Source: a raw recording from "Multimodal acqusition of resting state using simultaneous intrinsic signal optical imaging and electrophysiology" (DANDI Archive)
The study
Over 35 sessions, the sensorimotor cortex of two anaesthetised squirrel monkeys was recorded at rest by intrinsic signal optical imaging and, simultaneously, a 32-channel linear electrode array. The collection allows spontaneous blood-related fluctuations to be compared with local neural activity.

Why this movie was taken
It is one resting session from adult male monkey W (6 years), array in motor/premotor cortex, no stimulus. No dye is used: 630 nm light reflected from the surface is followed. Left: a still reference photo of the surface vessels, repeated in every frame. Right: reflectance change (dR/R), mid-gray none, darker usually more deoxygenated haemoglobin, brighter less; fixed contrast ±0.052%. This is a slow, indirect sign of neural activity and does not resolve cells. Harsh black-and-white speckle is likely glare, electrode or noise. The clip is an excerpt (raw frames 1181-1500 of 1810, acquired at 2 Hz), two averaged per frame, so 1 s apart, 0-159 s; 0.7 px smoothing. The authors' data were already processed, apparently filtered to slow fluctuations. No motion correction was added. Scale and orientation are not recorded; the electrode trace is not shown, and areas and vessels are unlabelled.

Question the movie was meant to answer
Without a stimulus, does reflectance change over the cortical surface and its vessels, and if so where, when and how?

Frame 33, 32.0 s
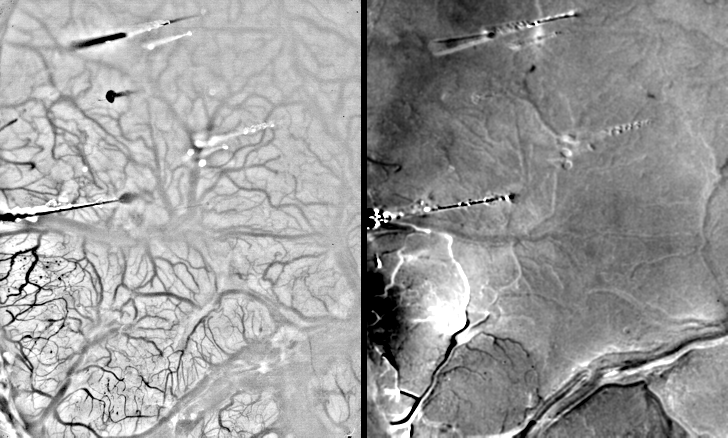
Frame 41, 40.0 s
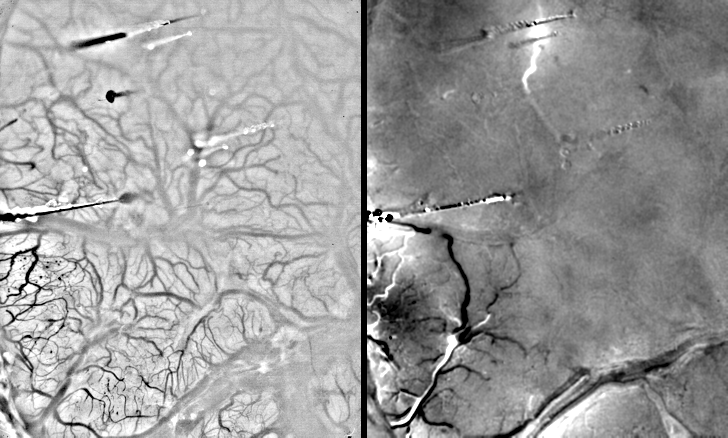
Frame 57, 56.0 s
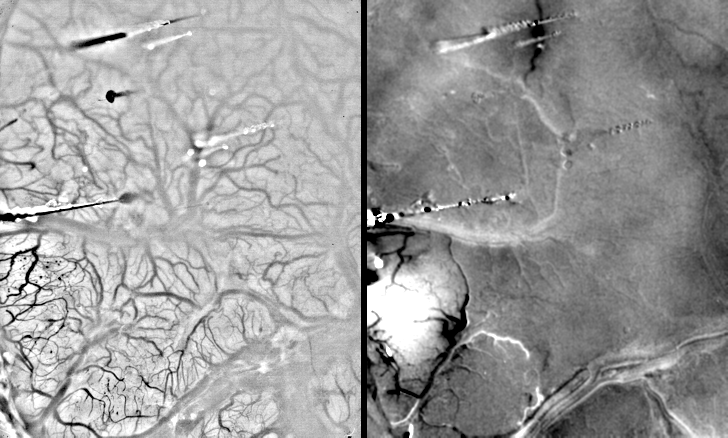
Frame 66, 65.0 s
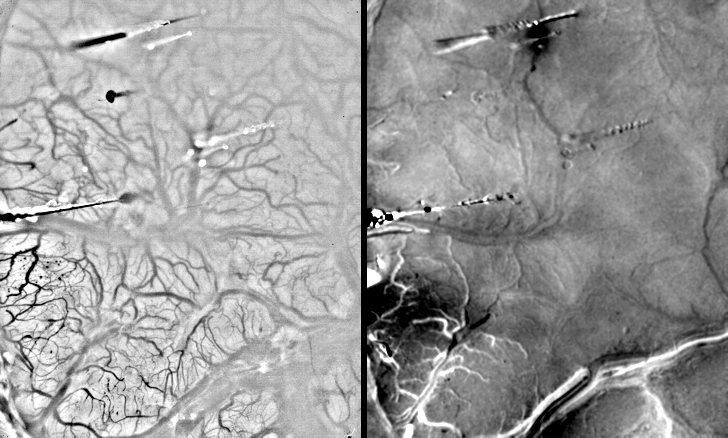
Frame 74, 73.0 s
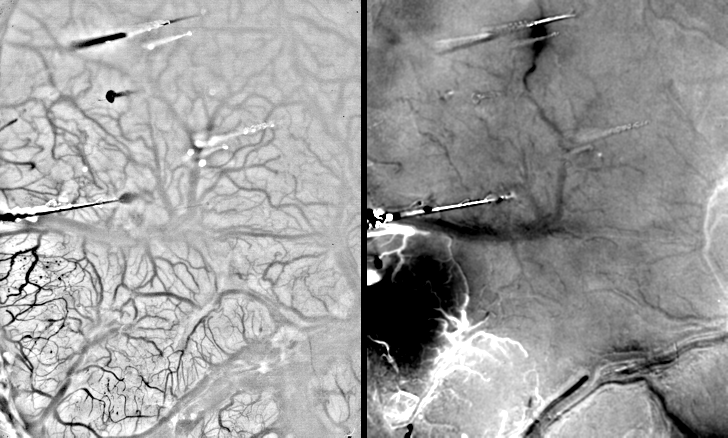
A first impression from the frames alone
The junction side of the patch repeatedly leads the outer side, as if a phase wave crosses the tissue outward. Seen: the junction side brightens first and the outer side follows at 31 then 36 s, 45 then 49-54 s, 72-77 then 79-81 s, and 148 then 154-158 s. Darkening has the same order: junction about 40 then outer 45 s, 49-54 then 63-65 s, and 84-86 then 95 s. In between, the patch is split into opposite halves (31-32, 49, 86, 148-149 s). Inference: the resupply toward the junction reported near 56 s may not be a reversal, because the junction had already peaked at 43-45 s. One slow wave would then explain apparently changing inlets. Exceptions: junction brightening at 13-18 and at 95 s was not followed by a clear outer surplus. Travelling vasomotion is known along surface arteries in rats (the paper cited in the notes); a repeated outward lag across tissue would be a different observation.

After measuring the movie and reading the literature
No consistent outward wave across the cortex patch
In one resting anaesthetised monkey, slow brightness changes in a small cortex patch moved away from a vessel junction in 9 of 19 cases and toward it in 7, so one repeating outward wave is not supported, although brightening more often went outward and darkening inward.

Three tests that the question needs could not be run: a match to blood-supply territories, the same patch in other sessions, and the full, unclipped recording.

The patch lies at lower left of the reflectance panel, between a vessel junction and the image edge. The first reader proposed that its slow changes start at the junction and cross the tissue outward, as one repeating wave. On the main line, 9 of 19 fronts ran outward, 7 inward and 3 were simultaneous; other lines were also mixed.

Part of the observation is there. Brightening sweeps outward at about 27-34 and 73-77 s, with smaller lags near 140 and 152 s, and the patch is often split into opposite halves. But brightening from 47 to 58 s runs inward from the edge to the junction. The apparent resupply toward the junction near 56 s is therefore not explained away. Darkening is mostly inward on this line, 6 of 9 fronts.

A dominant outward wave is excluded as far as this clip allows. Average outward speed is indistinguishable from zero, whereas clipped synthetic waves are recovered correctly. A wave holding three quarters of the variance would be detected in at least 90% of simulations; one holding a quarter in only 19-51%, so a minor wave remains possible.

The best account is two neighbouring, mostly standing zones with different strength and pace. Two fixed patterns carry 80% of patch variance, and randomly timed standing patterns give a similar net direction. This is incomplete: rebuilding from two patterns loses the inward 47-58 s front, and the opposite directions of brightening and darkening exceed what independent zones give (p=0.02, post hoc). That asymmetry persists at three brightness thresholds on three of four overlapping lines, not clearly on the fourth. So the zones are probably coupled. Why is untested; separate vessel territories are an inference.

Could processing cause it? The median over small blocks, two-frame averaging and clipping were also met by synthetic waves only in part: clipping was simulated, the authors' temporal filtering was not. Filtering can create rhythmic-looking rebounds and alter apparent order between zones of different tempo. The excerpt is 320 of 1810 raw frames, too short to settle rare or weak patterns. Rigid motion explains little.

In five other movies the patch was not found. Two showed net leftward drift in a different patch, one with a travel index like the synthetic waves, uncorrected for multiple tests.

The record reports no propagation. The nearest opened paper describes local slow oscillating regions with phase gradients in human cortex; waves along rat arteries and through rat cortex are also known. Only the unproven brightening-darkening asymmetry would be new.

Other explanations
1) One repeated outward phase wave dominating the patch. For: 6 of 7 directed brightening fronts outward. Against: 6 of 9 darkening fronts inward; a wave with 75% or more of variance gave net counts as low as the data in 0% of simulations. About 5%. 2) A minor outward wave (about a quarter of variance), or genuine outward spread on some cycles only (27-34, 73-77 s), on top of standing zones. For: smooth fronts; low power to exclude it; sign boundaries move up the trunk vessel in frames 32-46. Against: equally smooth inward front at 49-58 s; pooled velocity about zero. About 25%. 3) Coupled breathing border: the junction is relatively brighter at both transitions, so brightening reaches it first and darkening last. For: asymmetry p=0.02 post hoc, same direction at three threshold levels (-30, 0, +30) on three of four lines, so a mid-gray threshold alone does not produce it; weak or absent on the NW line. Against: small n, post hoc, overlapping lines, one clip; mechanism unknown. About 30%, overlapping with 2 and the main account. 4) Motion or display. A rigid-shift regressor explains median 1.1%, maximum 4.3% of fine structure, so motion is unlikely; clipping was included in the simulations. Under 8% as the whole cause. 5) Neural spread: cannot be tested, electrode trace not shown.

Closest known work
NEAREST: PMC6099526 (opened, passages): human cortex, slow oscillations in localised regions, each with its own frequency and continuous phase variation of seconds, up to 15 s; the authors say a directed wave and one oscillating network cannot be told apart. Same: local patches with own tempo and apparent lags. Differs: human, near 0.1 Hz, oxy/deoxy separated, stationary oscillation. Left as new: only a possible difference in direction between brightening and darkening, unproven. Others: PMC12715225 (opened, passages): anaesthetised rat, near 0.1 Hz vasomotion driven by the arterial tree, sometimes a slow wave along surface arteries, proximal leading. Differs: arteries, faster rhythm. PMC12159494 (opened, passages): rat vasomotion waves between penetrating vessels through tissue, in opposite directions and with static events, increased by inflammation. PMC12361817 (opened, passages): mouse; vasomotion is patchy and transient, regions independent or clustered. Broggini et al. 2024, PMC11257831 as cited in a check: not opened (the id tried in a check, PMC11257833, was one I misread from the reference list, and was unavailable); known only through citations.

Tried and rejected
Rejected: reading peak order, because 10-53% of frames are clipped. Whole-clip lag correlation was non-significant and unstable. My first account of the asymmetry as a mid-gray threshold effect was dropped after a check showed it at other thresholds and beyond independent standing modes. Vessel-to-zone correlations are too weak or contaminated to name inlets. First control run crashed on an array-shape bug and was rerun. The patch was not registered in other sessions; no clear match was visible.

